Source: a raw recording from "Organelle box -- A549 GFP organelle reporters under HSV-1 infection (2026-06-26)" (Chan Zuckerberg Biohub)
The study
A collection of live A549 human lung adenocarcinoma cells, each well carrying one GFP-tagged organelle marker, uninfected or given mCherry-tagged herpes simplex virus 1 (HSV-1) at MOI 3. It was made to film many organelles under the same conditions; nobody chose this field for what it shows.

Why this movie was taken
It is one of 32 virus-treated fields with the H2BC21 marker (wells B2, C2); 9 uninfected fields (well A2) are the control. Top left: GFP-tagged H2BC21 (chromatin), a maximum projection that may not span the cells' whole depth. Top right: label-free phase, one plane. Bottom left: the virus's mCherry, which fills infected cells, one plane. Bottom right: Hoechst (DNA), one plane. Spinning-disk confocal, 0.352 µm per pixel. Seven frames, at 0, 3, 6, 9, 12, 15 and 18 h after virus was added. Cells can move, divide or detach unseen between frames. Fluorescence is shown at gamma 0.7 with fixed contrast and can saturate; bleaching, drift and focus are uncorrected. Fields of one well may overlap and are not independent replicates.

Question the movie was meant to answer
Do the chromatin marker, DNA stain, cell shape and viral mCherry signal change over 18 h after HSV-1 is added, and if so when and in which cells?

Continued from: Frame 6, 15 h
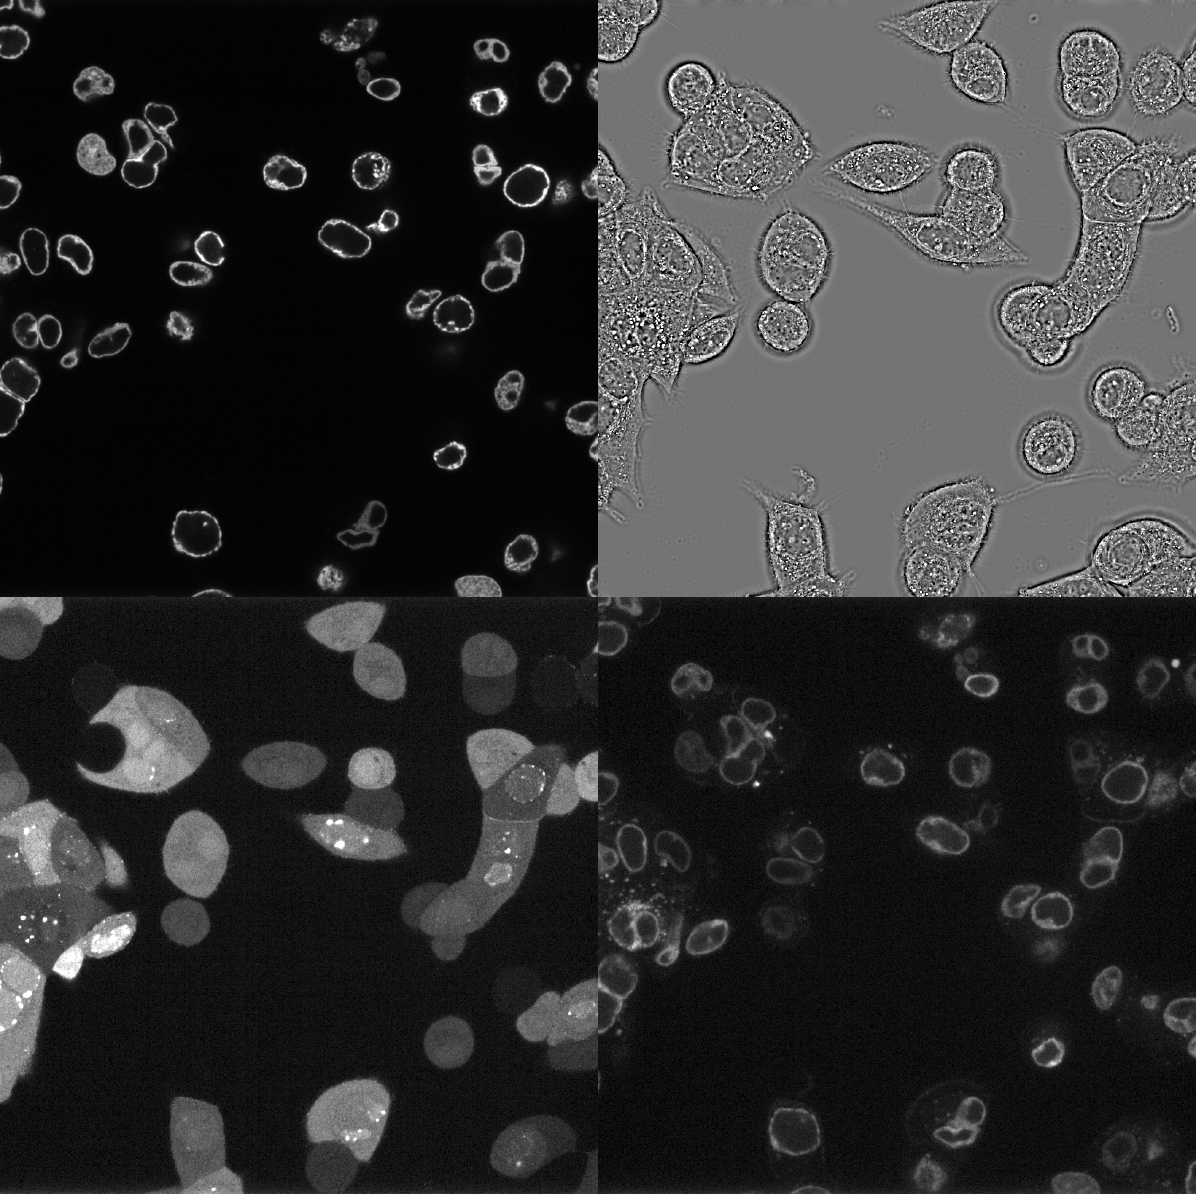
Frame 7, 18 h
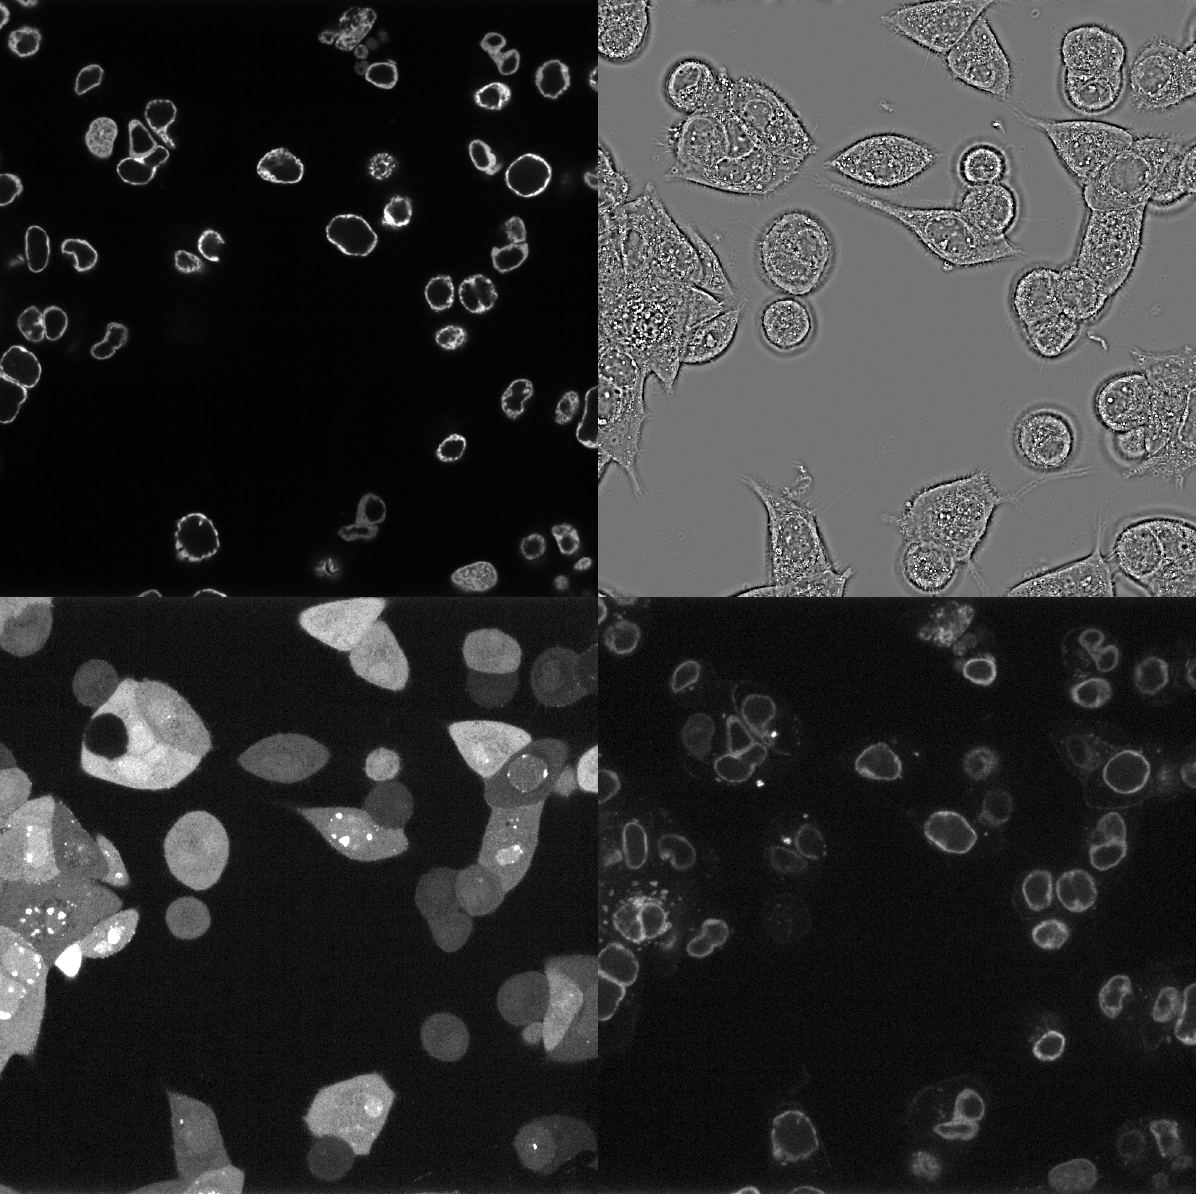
By 18 h infection is approaching saturation, with the last slow cells catching up. The rounded cell at the upper-left island's edge now has clear diffuse mCherry around a hollow H2B rim, and a round cell beside the lower-right cluster has gone from barely detectable to obvious reporter as its nucleus opened into a void. The exceptions support the link: the mottled upper-left nucleus sits in a cell with no detectable mCherry, now almost ringed by its bright neighbour, and a lower-right cell also keeps mottle without reporter. They may have escaped infection or blocked it early.

In the speckled left-island cell, mCherry puncta have enlarged and gathered around or within its paired nuclei. One central round cell has drawn in from about 190 to 110 square micrometres in the reporter plane, its chromatin reduced to specks. It looked the same at 9 h and then widened, with a large hollow nucleus at 15 h, so this is probably another change of rounding or depth, although death cannot be excluded. The small patch noted at 15 h has nearly vanished, though that cell retains mCherry, so it may have left the imaged depth. Most infected cells still hold their reporter, so widespread lysis has not begun.

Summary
HSV-1 turns the host nucleus into a site of viral gene expression and, from other work, viral DNA replication. At 0 h, H2BC21 and Hoechst showed mottled interphase chromatin, and no cell had mCherry. By 3 h many cells had rounded, a left-edge cell expressed weak reporter, and a few nuclei had dark voids. At 6 h reporter was clear in a subset, most of whose chromatin formed rims or clumped shells, and by 9 h most of the field was positive. By 12 h most infected nuclei had lost much of their central chromatin, many to a thin rim around one large void, probably merged replication compartments; others kept bands until later. In Vero cells such compartments also merge while chromatin moves to the rim (PMC6832731). Late cells followed at 15–18 h, while reporter rose or levelled off in early ones and collected in puncta and some nuclei. Several rounded cells spread again. The staggered onset probably reflects differences in virus dose and cell permissiveness, although later spread is possible. At 18 h most infected cells remained attached and held their reporter; no death was clearly seen.

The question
This movie answers it largely. All four features change. Chromatin and DNA marginate together, first in a few cells at 3 h, clearly in most mCherry-positive cells at 6 h and in most infected cells by 12 h. Reporter is first seen at 3 h and spreads by 9 h. Voids preceded clear reporter in some cells, whereas a left-island cell had clear reporter at 6 h while still mottled, so the order is not fixed. Reporter-free cells that kept their mottle through 18 h tie margination to infection. Three uninfected fields support this: none developed marginated nuclei or reporter, their cells stayed spread and covered more substrate, and they kept dividing. Here covered area fell from about 71% to 52% by 6 h, and no mitotic figure was seen after a probable one at 3 h. Rounding therefore goes with the virus treatment, but it partly reverses and occurs without detectable reporter, so it marks infected cells poorly. Hoechst fades in both conditions. Three-hour gaps limit tracking.

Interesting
1. The voids are dim in Hoechst, although replication compartments should contain viral DNA. They hold about a fifth of the rim's signal, slightly more than cytoplasm, and some of that may be blur from the rim. Viral DNA may be too dispersed, or too GC-rich for an AT-preferring dye. The dimness is clear; the cause is uncertain. Labelling ICP8 and newly made DNA (EdC), with full-depth stacks, would test it.

2. Rounding is reversible during infection: the triangular cell rounded by 3 h, then re-spread by 12 h, after its reporter had risen and levelled off. Adhesion may be lost early and rebuilt. Imaging alone is unlikely to be the cause, because uninfected fields did not round, but something in the inoculum other than infection could be. I am confident of the shape change, not of its cause. Mock-inoculum and UV-inactivated virus controls, with paxillin and actin imaging, would separate these.

3. One upper-left cell kept mottled chromatin and no detectable reporter at 18 h, although its strongly infected neighbour almost surrounded it. It may have received no virus, blocked or silenced it, or not yet been reached by progeny. Its state is clear, its mechanism unknown. Longer imaging, then viral-genome FISH with ICP4 and interferon-response staining, would distinguish these.

